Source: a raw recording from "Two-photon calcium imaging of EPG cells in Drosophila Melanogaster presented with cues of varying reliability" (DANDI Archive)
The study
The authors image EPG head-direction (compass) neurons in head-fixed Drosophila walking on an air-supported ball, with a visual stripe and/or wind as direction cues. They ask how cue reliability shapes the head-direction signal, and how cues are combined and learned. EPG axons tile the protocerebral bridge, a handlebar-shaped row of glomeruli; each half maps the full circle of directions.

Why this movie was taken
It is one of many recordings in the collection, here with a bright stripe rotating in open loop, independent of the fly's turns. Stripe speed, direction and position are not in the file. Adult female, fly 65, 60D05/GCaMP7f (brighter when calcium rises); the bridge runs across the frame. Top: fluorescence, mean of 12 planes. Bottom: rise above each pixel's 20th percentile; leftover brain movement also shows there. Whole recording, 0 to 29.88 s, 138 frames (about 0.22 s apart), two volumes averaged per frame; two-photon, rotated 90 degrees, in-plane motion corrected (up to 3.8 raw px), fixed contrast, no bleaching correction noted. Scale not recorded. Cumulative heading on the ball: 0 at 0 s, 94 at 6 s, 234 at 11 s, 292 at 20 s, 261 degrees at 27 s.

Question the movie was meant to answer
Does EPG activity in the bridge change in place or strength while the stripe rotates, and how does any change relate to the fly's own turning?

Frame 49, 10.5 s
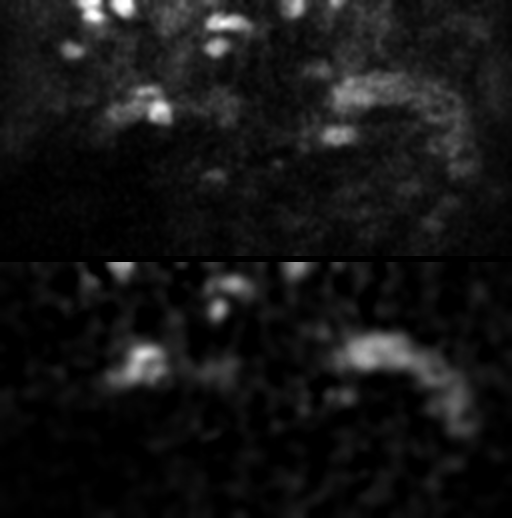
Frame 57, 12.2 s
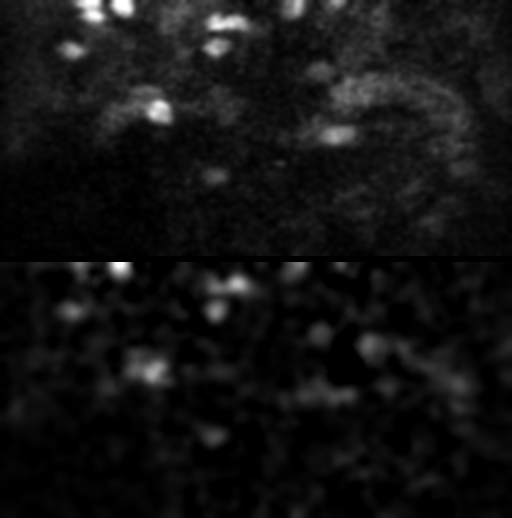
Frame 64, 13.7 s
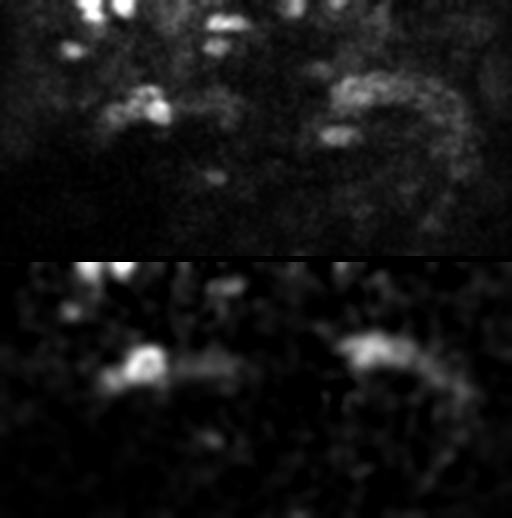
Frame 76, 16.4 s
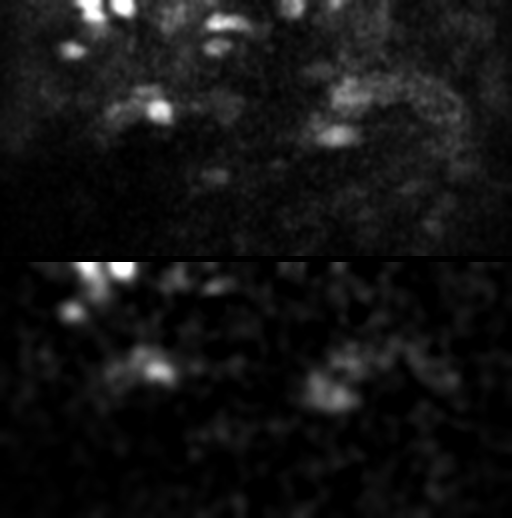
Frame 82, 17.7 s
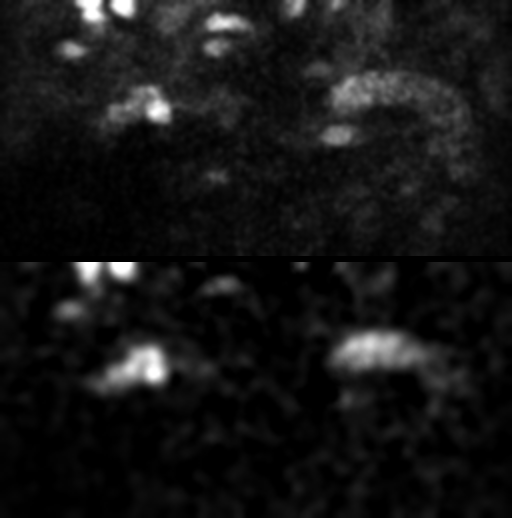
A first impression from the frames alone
The place where the paired EPG peaks restart seems to drift in one direction from cycle to cycle. Seen in frames: at 10.0 s the refilled arch reaches its outer end. At 13.5-13.7 s only a weak outer tail remains. At 17.7 and 21.2 s the tail is almost gone. At 25.5 and 29.0 s the peak sits at the inner end of the arch. The opposite half changes in step: a weak midline-side band at 10.5-13.7 s disappears by 15.3 s, and the outer flank becomes a larger share of the patch by 21.2-29.0 s. Established: both halves carry one map, so inward on one side should pair with outward on the other, as here. Heading on the ball does not run one way over this time (about 234 at 11 s, 292 at 20 s, 261 at 27 s), so turning does not simply explain it. Inference: the offset between stripe and compass may be creeping, for example by low-gain self-motion input or plastic change of ring-neuron to EPG inhibition under a decoupled stripe. The notes say only that peaks return near the same place. The 22.9 s outer excursion interrupts the trend, and slow depth drift could mimic it.

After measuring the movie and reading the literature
Compass peaks restart ever further along
In one recording of one fly watching a circling stripe, six restarts of the brain's compass signal came at steadily shifted places, but one large excursion broke the series, the fly's other recording moved the opposite way, and neither turning nor learning is shown to be the cause.

Two tests this claim needs could not be run: phase at known stripe position, and a check with depth-matched planes. A third, turning as a sufficient explanation, came out against it.

EPG neurons hold the fly's sense of direction as a bump that appears in both halves of the bridge. Here a stripe circled regardless of the fly's turns. The first reader saw each restart of the paired peaks shift: inward on the right, outward on the left.

At the reader's six restart times this is there. The right half moves inward at 5 of 5 steps and the left outward at 4 of 5, as one map should. In-plane motion, saturation and repeated frames do not explain it. But the times were chosen by eye, and the halves share one bump. Adding the outward excursion at 22.6 s removes significance. Eight arch peaks over the whole trial show no one-way trend, and the 26 s peak is back near that at 3.5 s. Slopes at fixed phase of an inferred 3.81 s cycle depend on the phase chosen. The same fly's other trial moves slowly the opposite way, and three other flies mostly hold cycle phase.

Turning may carry part of it. From 3.5 to 14 s the fly turned 192 degrees while bump phase plus heading stayed within 103-127 degrees, with the closed-loop sign. This is one of two trials, about three independent windows and four of eight peaks. After correction for choosing the window it is not significant (p 0.075-0.118), and the heading from the other trial fits this bump nearly as well or better. In the other trial the fit fails. From 13.6 to 25.5 s restarts keep shifting while heading barely changes, so the reader was right that turning does not simply explain the later part.

The bump does not appear to circle with the stripe: it nets between -0.6 and +0.3 turns where nearly 8 would be expected, though weak outer signal may hide wraps. What is seen is a wobble near 0.26 Hz over slower movement, including a large jump around 21-23 s.

The ordered restarts are therefore real as measured at those times, in one trial of one fly. Whether they reflect turning, wandering, plastic creep or depth drift cannot be told. I favour weak visual drive with partial self-motion and slip (about 40%), over wandering (30%), creep (20%) and depth (10%). Turn following with slow slips is published for darkness (PMC5440168); the source's Extended Data Fig. 7 covers this stimulus but could not be viewed. What remains new is small: six ordered restarts, unrepeated. Stripe position and depth-resolved volumes would decide.

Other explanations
1. Random wandering of a weakly anchored bump, with both heading match and restart trend partly by chance: about 30%. For: opposite slow direction in the fly's other trial, no specific heading match, large excursion at 22.6 s. Against: six ordered restarts (p 0.003), linear trend p 0.038.

2. True progressive creep of the stripe-compass offset (plasticity or low-gain self-motion): about 20%. For: the same two results, and residual restart shift without net turning after 13.6 s. Against: 22.6 s excursion removes significance, fixed-phase slopes disagree, 26 s peak resembles 3.5 s, no repeat in 4 movies. Mechanism untested.

3. Slow depth drift: about 10%. For: 12-plane mean, not testable; some bodies brighten with time. Against: map-consistent paired change, negligible in-plane drift, putative somata alternate with bridge segments. Somata at other depths could alternate through drift too.

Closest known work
Nearest: PMC5440168 (opened, passages read): the EPG bump follows turns in darkness, with drift and larger low-frequency shifts from heading. Same: turn following plus offset slip. Differs: ellipsoid body, darkness, no rotating stripe. Left as new: only the ordered shift of six restarts in one open-loop trial, unexplained and unrepeated.

PMC12321575 (opened, passages read): same dataset and stimulus; no cycle-wise drift in the passages read.

PMC12724720 (preprint, opened, passages read): offset variable in darkness, consistent with a closed-loop cue; no open-loop rotation in those passages.

PMC11349202 and PMC9286743 (abstracts only): models of cue plasticity and path integration.

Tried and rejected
- Turning as a sufficient cause: rejected. Window-corrected p 0.075-0.118 and the swapped heading fits as well.
- One heading gain for all flies: flies 68 and 64 give R 0.16-0.17; fly 63's ball record is implausible (thousands of degrees) and was not used.
- Fixed-phase test at 3.75, 3.81, 3.87, 4.0 s: no consistent slope. The same test finds locking in flies 68, 64, 63 (R 0.95-1.00).
- In-plane motion, repeated frames, saturation: rejected. Depth: not testable.
- Segment choice: 18 alternatives give the same heading fit. Segments only approximate glomeruli, and the left half is visible only in part.
- Projection, averaging, excerpting: the 12-plane mean could turn depth drift into apparent shift; two-volume averaging (0.22 s) is too short to create a trend over 20 s. The 30 s clip gives only 6 restarts and cannot separate trend from slow wandering. The 20th-percentile baseline affects centroids: peak statistics changed with it. The restart result was run at that baseline only.

